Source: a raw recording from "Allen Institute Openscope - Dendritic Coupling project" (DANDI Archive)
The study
The project images distal apical dendrites and cell bodies of pyramidal neurons at the same time in awake mice, and asks whether their coupling depends on how well visual input matches predictions. Mice were habituated to Gabor sequences and natural movies, whose patterns were violated in later sessions.

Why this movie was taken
It is one excerpt of many sessions, not chosen for its content. Head-fixed male mouse 660986 (Rbp4-Cre;Camk2a-tTA;Ai93, 91 days old), primary visual cortex, GCaMP6f in layer 5 pyramidal neurons (brighter when calcium rises). Two-photon, two planes at once: left, nominal depth 16 µm, aimed at apical dendrites; right, 347 µm, aimed at cell bodies. Bright cells can ghost at the same spot in the other panel. Clip 0 to 42.55 s, 160 frames, each averaging 3 raw frames (11.2 Hz); motion-corrected and denoised; fixed contrast set separately per panel, gamma 0.7; scale not recorded. Movies: 'worms' reversed 0.7–9.7 s; 'Touch of Evil' forward 10.7–19.7 s, then reversed-then-forward 20.7–29.8 s; 'worms' reversed-then-forward 30.8–39.8 s; 'flower' reversed-then-forward from 40.8 s to the clip end; blank screen between. Mean running speed is listed as 0 throughout.

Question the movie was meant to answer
How does calcium activity in each plane vary over time during forward and reversed movies, and do the two planes vary together?

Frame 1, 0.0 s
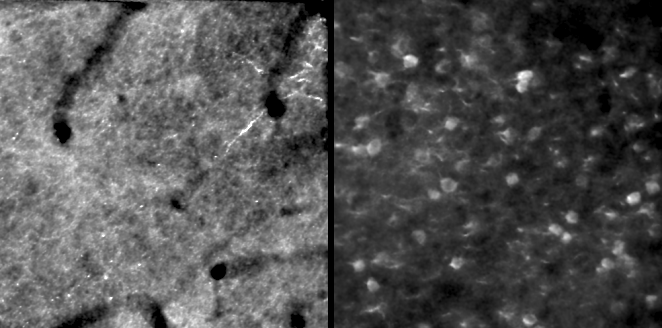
Layer 5 pyramidal neurons span most of the cortical depth: each cell body sends an apical dendrite toward the pia, where it branches into a tuft. In other work, tufts receive much feedback from higher areas while basal dendrites receive more local and feedforward input. Back-propagating spikes and dendritic calcium spikes can link the two ends, so simultaneous imaging asks whether tuft and soma calcium rise together as movies follow or violate learned order.

At 0.0 s the screen is blank and the mouse is listed as stationary, so this is a baseline before the reversed 'worms' movie. In the superficial plane, fine processes form a dense, diffuse GCaMP6f-labelled felt, interrupted by blood vessels that contain no indicator. One straight dendrite-like process and a spray of branches near a vessel outshine this felt, probably because calcium is raised in one or a few tufts, though strong expression would look alike. In the deeper plane, scattered cell bodies sit among short dendrite segments. Some are rings, because the indicator is largely kept out of the nucleus; others, including a bright touching pair, look filled, which may mean high calcium, heavy expression or a section missing the nucleus. Only change over time can separate resting brightness from activity, and nothing here shows which tuft belongs to which soma.

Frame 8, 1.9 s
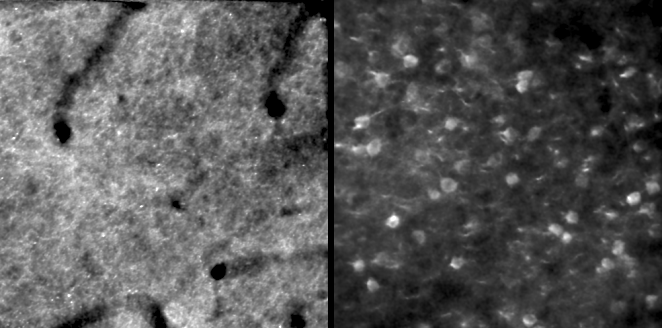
Calcium falls in the tuft and in one cell body, then new activity appears in a few others. The straight dendrite and the branches around the vessel dim together, losing most of their excess brightness by 0.5 s, and merge into the felt by 1.1 s. This settles the earlier doubt: they were bright from a calcium transient, not strong expression. Their shared decay suggests one tuft, or coactive tufts, cleared calcium after a dendritic spike or back-propagating spikes that preceded the clip. The upper cell of the touching pair fades over the same half second, by about two thirds, so it is a candidate parent, though no trunk links them. The fade starts before the movie at 0.7 s, so the movie did not cause it.

After movie onset the felt of fine processes brightens by roughly a tenth in both planes by 1.9 s, a diffuse rise that may reflect many weakly active processes. One deep-plane soma, barely visible before, emerges by 1.6 s and is bright at 1.9 s, probably from a burst of spikes. A second soma and its thin process also brighten. No comparable branch lights up superficially, but these cells' tufts may lie outside that plane. One presentation cannot separate a visual response from spontaneous firing.

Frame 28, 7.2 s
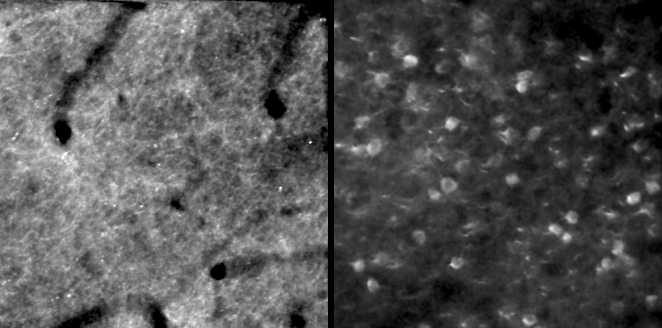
While the reversed 'worms' movie plays, small, changing groups of layer 5 neurons fire in turn rather than the whole population rising together. The soma with the thin process peaks at 2.1–2.4 s, declines, and rises again at 3.5 s; the first responder also has a second rise at 2.7 s and is nearly gone by 3.7 s. Repeated rises point to separate spike bursts rather than one long event.

At 3.7 s several somata are bright together. The strongest was faint until 3.2 s and now shows radiating processes, so calcium is raised in its proximal dendrites as well, probably during a spike burst. Most of this group has dimmed sharply by 4.5 s, consistent with GCaMP6f's fast decay. Three other somata take over at 5.1–5.6 s, another is brightest near 6 s, and by 7.2 s most are close to their resting brightness.

The 3.7 s coincidence could reflect a shared movie feature or an internal fluctuation. Superficially, the rounded patches that appear with the brightest somata match their positions and are probably ghosts. The one dendritic event is weak: a long, faint process near the field's edge and scattered puncta light at 5.1–5.4 s, alongside the three somata, and are gone by 5.6 s. So the planes overlap once here, but most somatic bursts have no visible branch, and those tufts may lie outside the plane.

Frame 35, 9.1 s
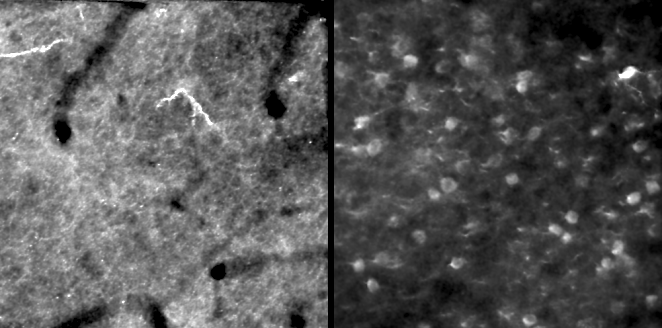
Near the end of the reversed 'worms' movie, strong, long-range dendritic activity appears in the tuft plane together with bursts in the cell-body plane. By 8.6 s two deep somata, one at each side of the field, have begun to brighten, while a straight superficial process is only just visible. By 8.8 s that process and a separate bent, branching dendrite are intensely bright along their visible lengths, so calcium has risen throughout these segments rather than at single synapses. This suggests regenerative spiking, either back-propagating bursts or dendritic calcium spikes.

One soma halves by 9.1 s. It is the cell with the thin process that burst at 2.1 and 3.5 s without these branches, which makes it a poor partner. The other stays bright, with thin dendrites lit beside it; it has not flared before, and it and the branches all peak at 9.1 s. That makes it the better candidate, but no trunk can be traced between planes. All begin to rise by 8.6 s, so at this sampling rate neither end can be said to lead. The small superficial patch beside the vessel matches the bright soma's position and is probably its ghost.

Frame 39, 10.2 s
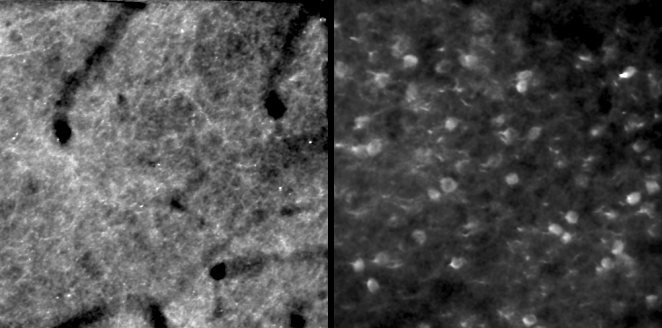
The first dendritic event ends as a second, separate one passes through the superficial plane. Calcium falls along the whole straight process and bent dendrite, leaving thin traces by 9.6 s and almost nothing by 10.2 s. From 9.4 s, and most clearly at 9.6 s, other segments light up: a beaded process, one beside the vessel, one at the field's edge, and short pieces farther away. They fade together by 10.2 s, so they may be pieces of one tuft crossing the thin plane, or several coactive tufts. They began before the movie ended at 9.7 s, so the blank screen did not trigger them.

The bright soma stays active through 9.9 s, outlasting the first branches, which weakens a match based on shared decay. It does not exclude a link: its own thin dendrites also dim sooner, probably because thin processes clear calcium faster. The patch beside the vessel fades with the soma, supporting the ghost reading. In the deep plane a small soma near the opposite edge and a fainter one elsewhere rise with the second event at 9.4–9.6 s and clear by 10.2 s. They are possible partners, though nothing traceable joins them to these branches.

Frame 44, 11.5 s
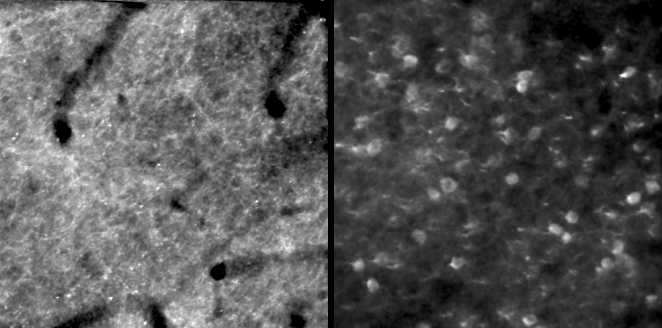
Calcium rises briefly in one superficial dendrite and then clears, while most deep somata hold their level. A thin process near the field's edge is barely visible at 10.2 s, begins to brighten by 10.4 s, is strongest at 10.7 s, and has nearly sunk back into the felt by 11.2 s. Its visible length lights up together, consistent with a small spike-driven transient, though a local dendritic event is possible. The rise precedes the forward 'Touch of Evil' movie, so the movie did not start it. No deep soma shows a clear matching transient, but its parent may lie outside the field.

The brightest deep soma fades a little further, and movie onset brings no new somatic burst by 11.5 s. The felt of fine processes does begin to brighten in both planes from 11.2 s. A cluster of fine puncta also appears from 11.2 s in one patch of the superficial plane, where similar puncta were faintly lit at 0.0 s. Because they are far denser in that patch than elsewhere, an axial shift of the brain is an unlikely cause; they are probably spines or thin branches cut in cross-section, with raised calcium.

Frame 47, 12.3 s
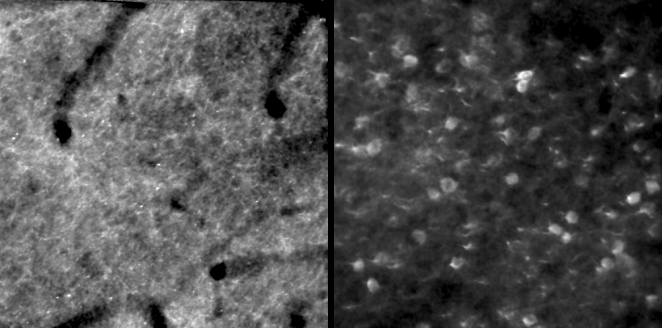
Calcium rises at about the same time in one layer 5 cell body, one superficial dendrite and a cluster of puncta, about a second into the forward 'Touch of Evil' movie. The upper cell of the touching pair, a dim ring at 11.5 s, is intensely bright by 11.8 s. It stays so at 12.0 s with a short process lit beside it, then falls partway by 12.3 s, consistent with a brief spike burst. Its partner changes much less, so the two bodies are not firing as a unit.

A thin superficial process beside a vessel at the field's edge lights up at 11.8 and 12.0 s and is gone by 12.3 s. The dendrites that faded with this cell at the start of the clip do not light now, and this process did not light then, so neither can be firmly assigned to it. Two short deep segments also brighten, so other cells are active. The faint superficial patch above the bright soma is probably its ghost.

The puncta peak at 11.8 s, slightly before the soma, and have mostly gone by 12.3 s. They were therefore a brief local transient. The felt brightens and dims with them in both planes.

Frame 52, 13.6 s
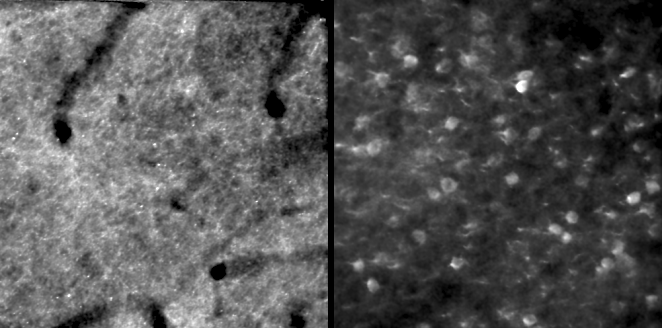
The touching pair of layer 5 neurons trades places: as calcium clears from the upper cell, its neighbour starts a stronger transient of its own. The upper cell sinks back toward a ring by 12.8 s. The lower cell begins to rise at 12.8 s, is intensely bright at 13.1 s, and is still high at 13.6 s, probably from a spike burst followed by slower decay or further spikes. Their opposite courses strengthen the view that these bodies fire separately, despite their contact.

A small, faint soma elsewhere in the deep plane also brightens at 12.8 s, peaks at 13.1 s and has nearly faded by 13.4 s, so its burst was probably shorter. The shared onset, two seconds into the forward movie, could reflect a common feature or chance.

No superficial branch clearly joins them. The faint patch there matches the lower cell's position and timing, so it is probably a ghost. This somatic activity has no visible tuft partner, although the tufts may lie outside the plane.

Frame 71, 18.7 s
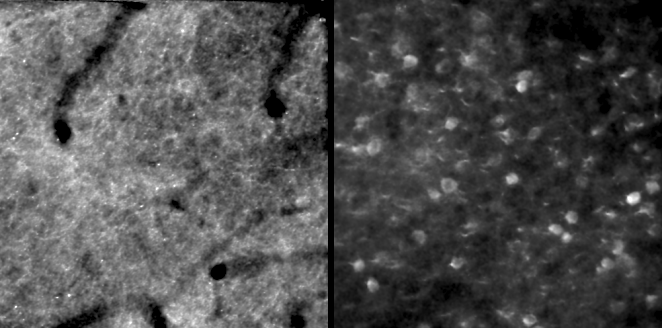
Two strong somatic bursts in layer 5 overlap with calcium in superficial dendrites, and a third dendritic event then passes with no bursting soma. The lower cell of the touching pair starts a second, larger rise at 13.9 s and peaks near 14.2 s. Beaded branches at several scattered sites light one or two samples later, at 14.5 s, with a small angular deep profile, and clear by 15.0 s. That lag is longer than back-propagation of one burst would give, so the pairing is uncertain. The soma has fallen well below its peak by 15.0 s, with a tail lasting to about 18.7 s.

At 15.3 s another soma and four superficial pieces, including a kinked process and pieces beside a small vessel, begin to rise together. By 15.5–15.8 s the soma and its proximal dendrites are intensely lit, as are all the superficial pieces. This joint onset favours tuft–soma coupling in one cell, although no trunk is visible. The branches fade by 16.6 s, long before the soma. An irregular profile beside the soma brightens at 17.1 s.

At 17.9–18.5 s a long thin process running to the field's edge, with fainter branches elsewhere, lights and clears while no soma flares; its parent may lie outside the field. The rounded superficial patches match the two somata and are probably ghosts.

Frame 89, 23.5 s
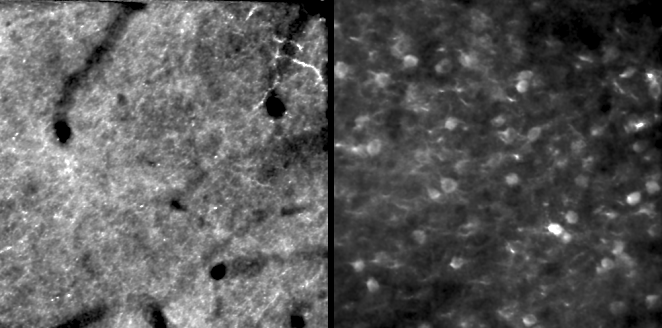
One layer 5 soma bursts before the blank screen, and dendrites then respond soon after the reversed 'Touch of Evil' movie begins. The soma is intensely bright at 19.0 s and back near baseline by 20.3 s, with no superficial branch beside it. The felt sinks to a low level in both planes through the blank.

Movie onset at 20.7 s brings a gradual brightening of the felt in both planes. At 21.4 s a set of superficial processes lights across one side of the field, with pieces near the middle, and clears by 21.9 s; a small deep soma or profile brightens at the same time. This could be a visual response, but one event cannot exclude chance.

A branching dendrite that straddles a superficial vessel brightens faintly at 22.2 s, dips, and rises again from 23.0 s to full brightness at 23.3–23.5 s, so weaker dendritic activity came first. A soma at the opposite edge flares at 23.0 s, and one touching a smaller neighbour flares at 23.3 s while the neighbour barely changes. By 23.5 s scattered deep segments are also bright, so several neurons fired within about half a second. Order and parentage remain unresolved. The bright deep spot at the edge lies near the lit branch, but the rest of that branch leaves no trace in the deep plane, so it is more likely a local deep structure than a ghost.

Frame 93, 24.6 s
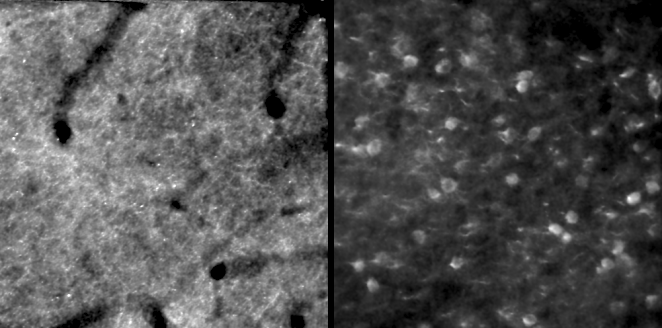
Calcium clears from the first group of dendrites while a second, wider wave passes through others, so the activity seen at 23.5 s moves on to new cells. The dendrite straddling the vessel halves by 23.8 s and is almost gone by 24.6 s. By 23.8 s a separate thin superficial process, two pieces near vessels at the field's edge and fainter pieces elsewhere are bright; they weaken unevenly and vanish by 24.6 s. They could be parts of one tuft or several coactive tufts.

In the deep plane, an oval soma flares with this second wave and is nearly back to a ring by 24.4 s, making it a candidate partner, though no trunk links them. A compact deep segment flares at 24.1 s, as other pieces fade. The soma that flared at 23.3 s falls quickly, then levels off above its earlier brightness. A ring-shaped soma at the edge brightens at 24.4 s without a clear superficial match, showing that somatic activity continues after most of the visible dendrites quiet. The deep edge spot beside it fades between 23.8 and 24.4 s, and so may be a process of that cell or of a neighbour.

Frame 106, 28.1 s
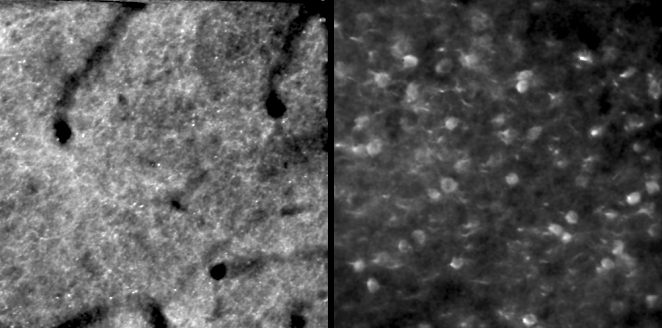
Layer 5 stays quiet in both planes through 26.2 s, then one cell body fires strongly, followed by weaker activity elsewhere. If 'Touch of Evil' switches to forward play midway, near 25.2 s, the reversal brings no somatic burst or bright branch within the next second.

By 26.8 s a soma previously lost in the haze is bright, and by 27.0 s it and its surrounding processes are intensely so, probably from a dense spike burst; it falls sharply by 27.6 s and is only faintly above its earlier level at 28.1 s. Two short deep segments light with it. Superficially, a few compact spots and a short branched process appear at 27.0 s, one sample after the soma, peak at 27.3 s and fade by 27.6 s. Soma-first timing would fit back-propagation, but the same soma burst at 3.7 s without lighting these pieces, so they are weak evidence for coupling. The faint patch beside a superficial vessel matches the soma's position and is probably its ghost.

At 28.1 s two other deep segments brighten and a small soma emerges beside a dim neighbour, without a clear superficial partner. Activity again passes between different cells.

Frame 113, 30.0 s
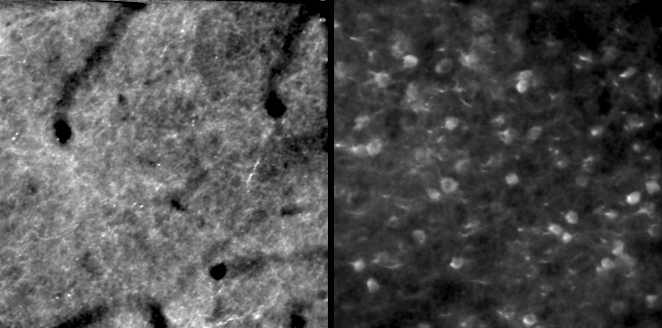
Somatic activity fades first, and then a strong dendritic event passes through the superficial plane with no clear partner below it. At 28.4 s an irregular soma, previously dim, flares beside a stable ring-shaped cell while a small angular deep profile brightens. The profile drops quickly, but the soma declines over about half a second, as after a brief burst. Another soma brightens modestly at 28.6 s, and by 28.9 s a deep dendrite segment and short superficial pieces beside a small vessel light up briefly.

The deep plane is then mostly quiet. By 29.4 s calcium is rising along a thin superficial process and a long branch at the field's edge; both peak near 29.7 s and weaken by 30.0 s. Their shared course suggests regenerative spiking in one tuft or coactive tufts. The parent somata may lie outside the deep plane, so this does not prove tuft-only spiking, but the two planes do not rise together here. The event precedes the blank screen at 29.8 s, so movie offset did not trigger it.

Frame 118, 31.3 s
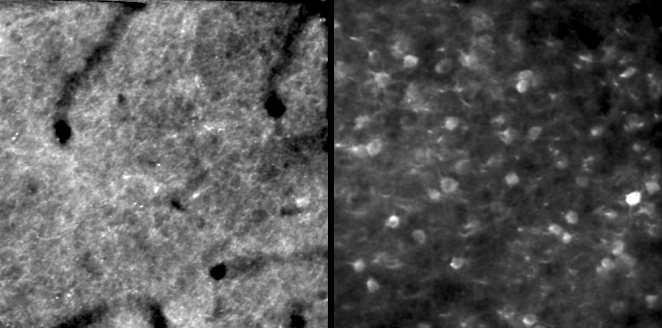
Layer 5 falls quiet over the blank screen, then becomes active in both planes within about half a second of the 'worms' movie starting at 30.8 s, and one tuft–soma combination repeats. Calcium from the previous dendritic event has cleared by 30.2 s, and neither plane shows a new event through 30.8 s.

At 31.0 s two well-separated deep somata begin to brighten, and by 31.3 s both are intensely lit, probably from spike bursts. One is the soma that burst at 15.5 s. The short superficial pieces that light by 31.3 s, including a kinked process and segments around a small central vessel, are the same ones that lit with it then. They show no comparable event at any time between. They are weaker now, reaching about a third of their earlier brightness. Two shared onsets, with different partners active each time, are the best evidence in the clip so far that tuft and soma belong to one cell, although no trunk is traced. In V1 layer 5 neurons, almost all tuft transients accompany somatic ones, while weaker somatic events fade on the way to the tuft (PMC6974354).

The felt also brightens in both planes from 31.0 s, as it did after earlier onsets, so a visual onset response is plausible. The rounded patch beside the edge vessel matches the soma's position and is probably its ghost.

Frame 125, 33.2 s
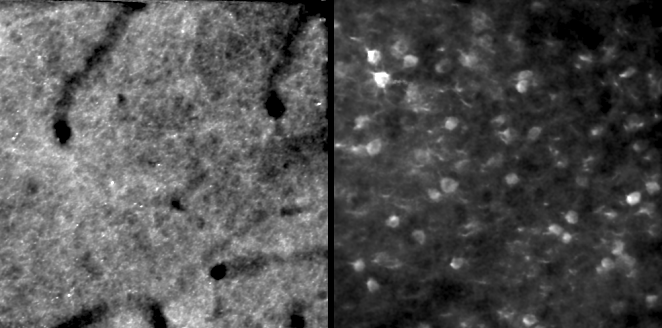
Calcium first clears from the onset group, and then two neighbouring layer 5 cell bodies burst together without an obvious dendritic partner. The two onset somata differ: the one that was barely visible before the movie goes on rising to 31.8 s and is still well above baseline at 32.6 s, so it probably kept spiking. The cell at the edge peaks at 31.3–31.6 s, halves by 32.4 s and then trails off. Its superficial pieces have mostly faded by 31.8 s. Many other thin dendrite pieces along the opposite edge light from 31.6 s, peak at 31.8 s and clear by about 32.4 s, as short deep segments and a ring-shaped soma also brighten. The felt peaks in both planes at 31.6–31.8 s, so this is the broadest shared rise after an onset so far.

After a lull, both neighbours go from faint at 32.9 s to intensely bright at 33.2 s. The lower, star-shaped cell shows calcium in its proximal dendrites too, consistent with dense spike bursts. Shared input or a common movie feature could synchronise them, about 2.4 s after onset, but one coincidence cannot exclude chance. No new superficial branch accompanies them, only faint patches at the somata's own positions that are probably ghosts; their tufts may lie outside that plane.

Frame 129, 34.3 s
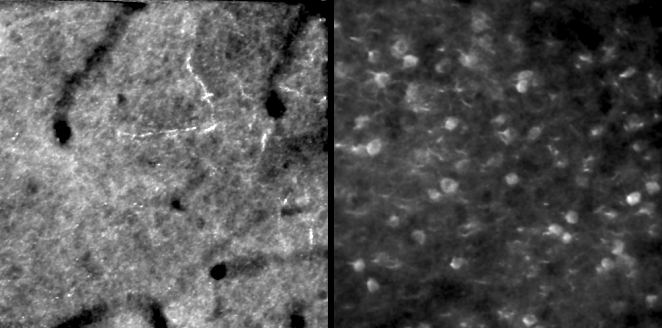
Calcium clears from the two neighbouring layer 5 somata before a widespread dendritic event begins in the superficial plane. Both cells stay intensely bright at 33.5 s, drop sharply by 33.7 s and are dim by 34.3 s, as expected once a short burst stops. By 34.0 s a long straight process, a bent branching dendrite and several pieces around the nearby vessel and toward the field's edge have lit together, and they persist at 34.3 s. This shared onset over long stretches suggests regenerative spiking in one tuft or several coactive tufts.

My earlier idea that the neighbours' tuft signal might come later now looks unlikely: back-propagation takes milliseconds, whereas these branches light at least half a second after the somata. No soma flares with them, but a few small deep segments brighten at 34.0 s and then weaken. These may be dendrites of active neurons whose bodies lie outside the plane, so the event need not be confined to tufts.

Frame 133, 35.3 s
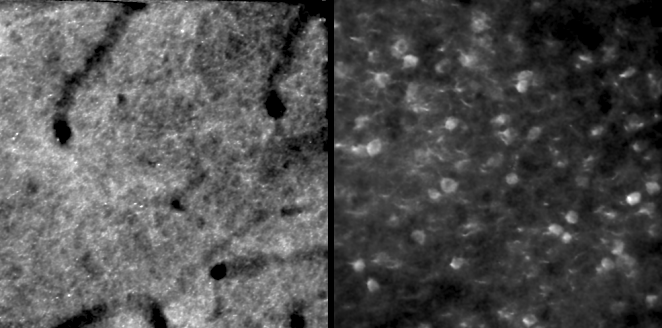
Calcium clears from the widespread dendritic event, and the superficial plane falls quiet. The straight process and the bent, branching dendrite are still bright along their lengths at 34.3 s, drop sharply by 34.5 s and have almost merged into the felt by 34.8 s. Pieces toward the field's edge fade on nearly the same course, supporting a shared spike-driven event that stopped without a further burst. The thicker piece beside the vessel lingers faintly, perhaps because it holds more calcium or clears it more slowly.

Most deep somata hold their level, so this dendritic decay has no population-wide counterpart. One faint, small soma that began to rise during the event is brightest only at 34.5 s and declines by 35.1 s, making it at most a weak candidate partner, while another small cell brightens modestly by 35.3 s without a superficial match. If 'worms' switches direction midway, near 35.3 s, the dendrites had already cleared, so the reversal did not end their activity, and any response to it would come later.

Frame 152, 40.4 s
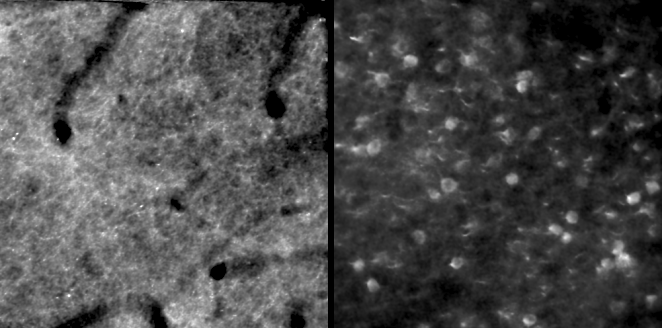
Layer 5 activity now stays largely somatic, passing between single cells while no bright branch appears in the superficial plane. If 'worms' switches to forward play near 35.3 s, no broad response is evident by 36.1 s. From 36.4 s one round soma begins to rise, and at 36.7–36.9 s it is intensely bright, probably from a dense spike burst. It falls sharply by 37.7 s and then declines slowly to 40.4 s. Two short deep segments, one of them near this soma, flare at 37.2–37.5 s as the soma is already dimming, so they probably belong to other cells. A cell at the field's edge brightens briefly at 38.0 s.

In a tight cluster, the upper cell flares from 39.3 to 39.9 s, around the end of the movie. By 40.4 s it has dimmed while its lower neighbour has brightened, so the two burst in turn rather than together.

No superficial branch joins these bursts. The faint patch beside the small central vessel at 36.7–36.9 s matches the first soma and is probably its ghost. That same soma also burst at 19.0 s with no branch lit. Its repeated lack of a partner suggests that its tuft lies outside this plane or that its bursts do not carry detectable calcium that far.

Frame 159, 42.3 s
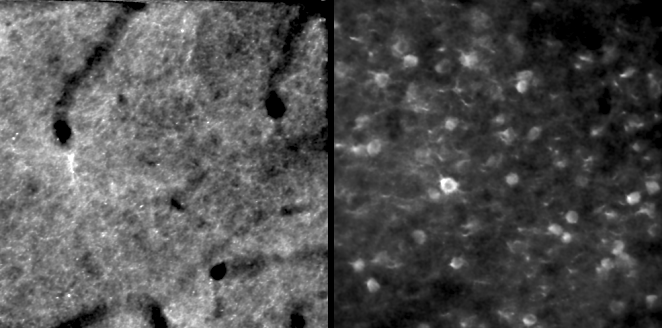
Layer 5 settles after the 'worms' movie, then one cell body and one superficial dendrite become active together. In the tight cluster, calcium clears quickly from the lower cell by about 41.2 s, and the felt reaches its lowest level of the clip in both planes near the 'flower' onset at 40.8 s. It then brightens gradually in both planes, but no soma or branch is recruited through 42.0 s.

By 42.3 s a ring-shaped soma flares, probably from a dense spike burst, while its smaller neighbour barely changes. Its nucleus stays darker because the indicator is largely excluded. Another soma brightens modestly. Superficially, a short tapering process beside the large vessel's dark end lights along its visible length. It lies away from the soma's matching position, so it is not that cell's ghost.

Both signals arise within about 0.3 s, which favours a back-propagating burst or dendritic spike shared by tuft and soma, but no trunk confirms they belong to one cell. At about 1.5 s after onset, a visual response remains possible, but one event cannot exclude chance.

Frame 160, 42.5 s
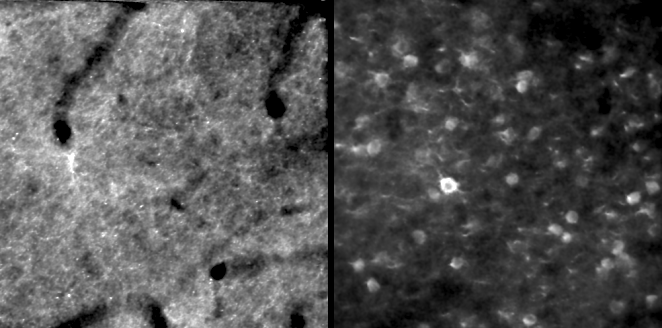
The ring-shaped layer 5 soma is still gaining calcium as the clip ends, so its burst is probably continuing, or the indicator is still catching up with spikes just fired. Its cytoplasm brightens further by 42.5 s, and two short processes on opposite sides of the cell body stand out more clearly, showing that calcium is raised in its proximal dendrites too. Its smaller neighbour and the surrounding somata hold their level, so this remains one cell's event rather than a population response to 'flower'.

The superficial process beside the large vessel stays lit, with little further rise. A faint row of beads may be starting to light along part of the process that was active at 14.5 s, when this soma was silent. Shared persistence over this short interval fits a coupled tuft and soma but adds little, because the clip ends before either signal decays.

Across the clip, bright dendrites and bursting somata sometimes rise together and sometimes separately, and only the pair active at both 15.5 and 31.3 s repeats. Without traced trunks or repeated presentations, these frames cannot tie that coupling to movie direction.

